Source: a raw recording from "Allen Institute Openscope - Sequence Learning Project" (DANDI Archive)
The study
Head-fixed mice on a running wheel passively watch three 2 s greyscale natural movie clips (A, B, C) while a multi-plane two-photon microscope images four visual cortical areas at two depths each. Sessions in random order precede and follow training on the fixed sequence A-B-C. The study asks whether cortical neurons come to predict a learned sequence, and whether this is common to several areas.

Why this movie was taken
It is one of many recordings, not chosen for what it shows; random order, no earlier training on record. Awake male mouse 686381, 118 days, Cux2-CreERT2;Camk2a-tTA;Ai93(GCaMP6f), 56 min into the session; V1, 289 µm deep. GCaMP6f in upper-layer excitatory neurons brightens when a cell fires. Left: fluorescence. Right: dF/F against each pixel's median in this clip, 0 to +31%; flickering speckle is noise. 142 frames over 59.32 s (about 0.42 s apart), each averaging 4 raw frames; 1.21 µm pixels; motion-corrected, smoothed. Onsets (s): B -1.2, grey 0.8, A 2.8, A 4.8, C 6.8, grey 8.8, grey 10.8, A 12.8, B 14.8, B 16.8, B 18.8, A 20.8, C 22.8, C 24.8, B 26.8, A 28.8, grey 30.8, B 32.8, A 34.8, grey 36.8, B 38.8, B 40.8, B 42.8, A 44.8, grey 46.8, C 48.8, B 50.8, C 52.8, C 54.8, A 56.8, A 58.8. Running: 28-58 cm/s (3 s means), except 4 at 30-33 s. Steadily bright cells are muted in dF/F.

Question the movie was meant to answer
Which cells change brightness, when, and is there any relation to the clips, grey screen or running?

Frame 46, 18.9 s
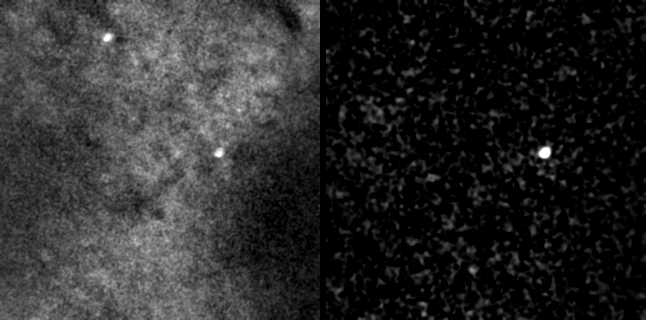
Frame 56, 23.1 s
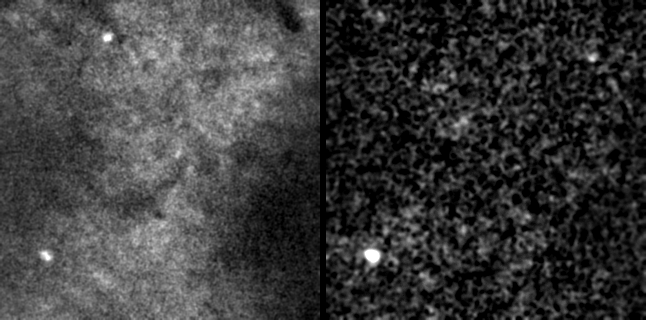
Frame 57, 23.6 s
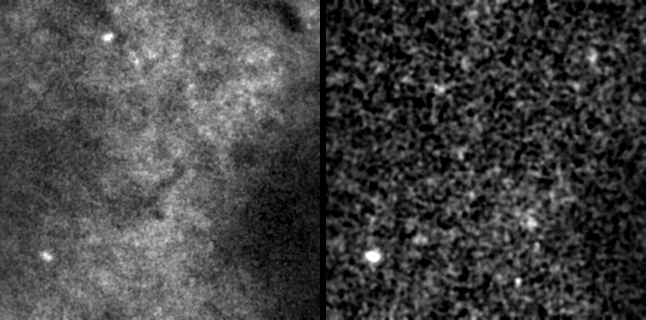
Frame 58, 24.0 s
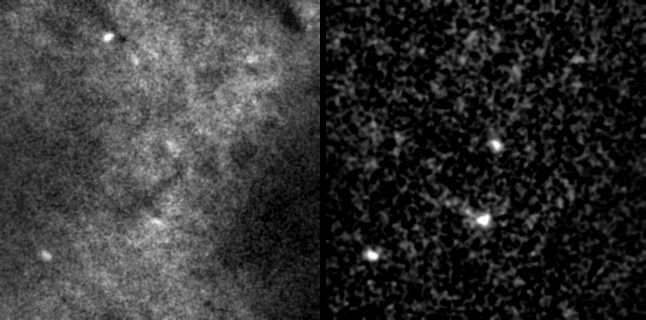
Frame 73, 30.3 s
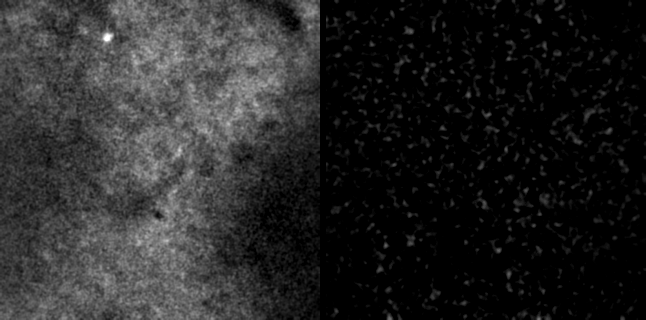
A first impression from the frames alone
End-of-B bursts occur at the first and second endings of both B triplets, not the third, and hardly after isolated B's. Seen: strong bursts at 16.8, 18.9, 40.8 and 42.9 s; faint or absent at the third endings and after the B's starting at 26.8 and 32.8 s. It also fires modestly in mid-A (45.9 s). The first B of a run cannot be known in advance to be followed by another in random order, so repetition itself does not explain the first burst. The second burst in each run peaks about 0.1 s after B has changed to B again. Inference: it may respond to the B-to-B seam, whose onset is the next B frame, or to late-B content with fluctuating gain. The seam idea predicts bursts at exactly the first two endings of a triplet, as seen, since the third ending leads to A.

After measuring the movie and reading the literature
One cell bursts when clip B repeats
In one minute of recording, one mouse visual-cortex neuron burst at all four moments when movie clip B ran straight into another B and never strongly at the six B endings followed by something else, but it did not repeat in the best-matching cell next day and may be an ordinary response to the last frames of B.

What cannot be tested comes first. The onset at the original frame rate, which would separate the main explanations, is not available, and the one chance of a repeat came out negative: next day, in an overlapping field of the same mouse, the best-matching cell was silent at all three B-to-B switches. The match is inferred, the mouse was still instead of running, and it had seen 500 A-B-C repeats, so this weakens the claim without refuting it.

The observation itself holds, for one cell of 70. It brightened by 24 to 56% at four of four switches from B to B, passed four noise SDs at none of six B endings followed by A, C or grey, and at none of five B starts after something else. Repeats of A, C or grey gave nothing. In 1000 time-shifted data sets no cell in six movies matched this exactly; a looser criterion was met in 8 to 22%. Image shift at the bursts was 0.1 pixel or less. Averaging four raw frames blurs the onset, but cannot create the selectivity.

One correction: the other B endings are not silent. They carry a rise of about 5%, centred on the soma, seen at every ROI size and as strong in none of 69 other cells. I chose this test after seeing the data. It suggests that the end of B excites the cell whatever follows. Timing leans the same way: on one clock the burst begins 0.06 s after the switch, while cells that respond to clip starts begin at 0.26 s or later; if stamps mark frame centres, it begins about 0.14 s before. Against this, the frame before each switch is at or near baseline, and the comparison cells are few and mostly watch other clips.

My reading, an inference, is that late-B frames drive the cell and a second B sustains the response while a different image cuts it short (about 40%). A pure response to the cut from B's end to B's start is about 30%, and random gain about 20%. These are close, so I call the interpretation undecided.

The nearest paper opened, PMC8397750, reports brief, movie-locked V1 bursts of variable strength; PMC2860500 shows that early responses depend on the image pair. What is left as new is one cell whose burst depends on the next clip. The record does not report it and no source paper was found. The full 70-minute recording, with all B endings sorted by next clip at the raw frame rate, would settle it.

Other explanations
1. Pure seam response: the cut from B's last to B's first frame is the preferred stimulus. About 30%. For: 4/4, 0/6, 0/5, common phase, baseline frame before. Against: weak rise at the other B endings, early timing, 0/3 next day (identity uncertain).

2. Late-B drive with random gain that happened to be large on the four B->B trials. About 20%. For: known trial-to-trial variability of movie responses (PMC8397750). Against: 1/210 for this cell; about 12 late-clip cell-clip pairs were seen over six movies, so roughly 6% after allowing for them (my arithmetic).

3. Repetition or prediction signal. Under 5%: A-A, C-C and grey-grey give nothing; the first burst of a run cannot be anticipated.

4. Running or arousal. About 3%: same-bin counterexamples; pupil and gaze unavailable.

5. Motion, display or neuropil artefact. Under 2%.

6. Spontaneous bursts falling there by chance. Under 1% (0/1000 shifts).

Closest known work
Nearest: PMC8397750, passages opened: mouse V1 responses to repeated movies are sparse time-locked episodes of variable gain. Same: brief movie-locked bursts. Left as new: dependence on which clip follows, in one cell.
- PMC2860500, passages opened: ferret areas 17/18; the first 90 ms signal the difference between current and previous image. Same: the image pair matters. Different: anaesthetised, static patterns, multiunit.
- PMC8397766, passages opened: V1 movie response peaks come and go between sessions, so next-day silence is weak evidence. Different: no clip-to-clip switches.
- PMC10849505, passages opened: learned grating sequences in V1; its held B has no visual change at the B-B boundary.
- PMC12803279, passages opened: local and global context for gratings in V1.
- PMC3472985, passages opened: monkey V1, response depends on interval after a preceding Gabor.

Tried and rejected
Against my reading:
- Frames just before the switch are at or near baseline, so firing clearly before it is not seen.
- Time-shift test at the strict criterion, 0/1000, speaks against chance more strongly than my first scan (15%) did.
- The next-day small late-B rise (12.5% before 12.8 s) is not usable: a bright neighbour about 10 px away had just fired.
Unsettled:
- Sub-frame timing depends on the unstated stamp convention. Neuropil and population responses to grey->clip rise at stamps of about 0.3-0.5 s, noisily, so either stamps are not frame starts or clips drive slowly.
- Next-day active-cell overlap is 16% against 6.5% by chance, above chance but modest.
Rejected: (274,56) in rec_16014914 and (158,46) in rec_16015014 burst at same-clip switches but also at others (4/18, 3/12). Several other late-clip cells fire whatever follows, so the method does find ordinary ones.
Averaging: each frame averages four raw frames, which blurs onset by about 0.4 s and could move it across the switch, but cannot create 4/4 against 0/6. The one-minute excerpt limits the count to ten B endings, and the cell was picked because it stood out.

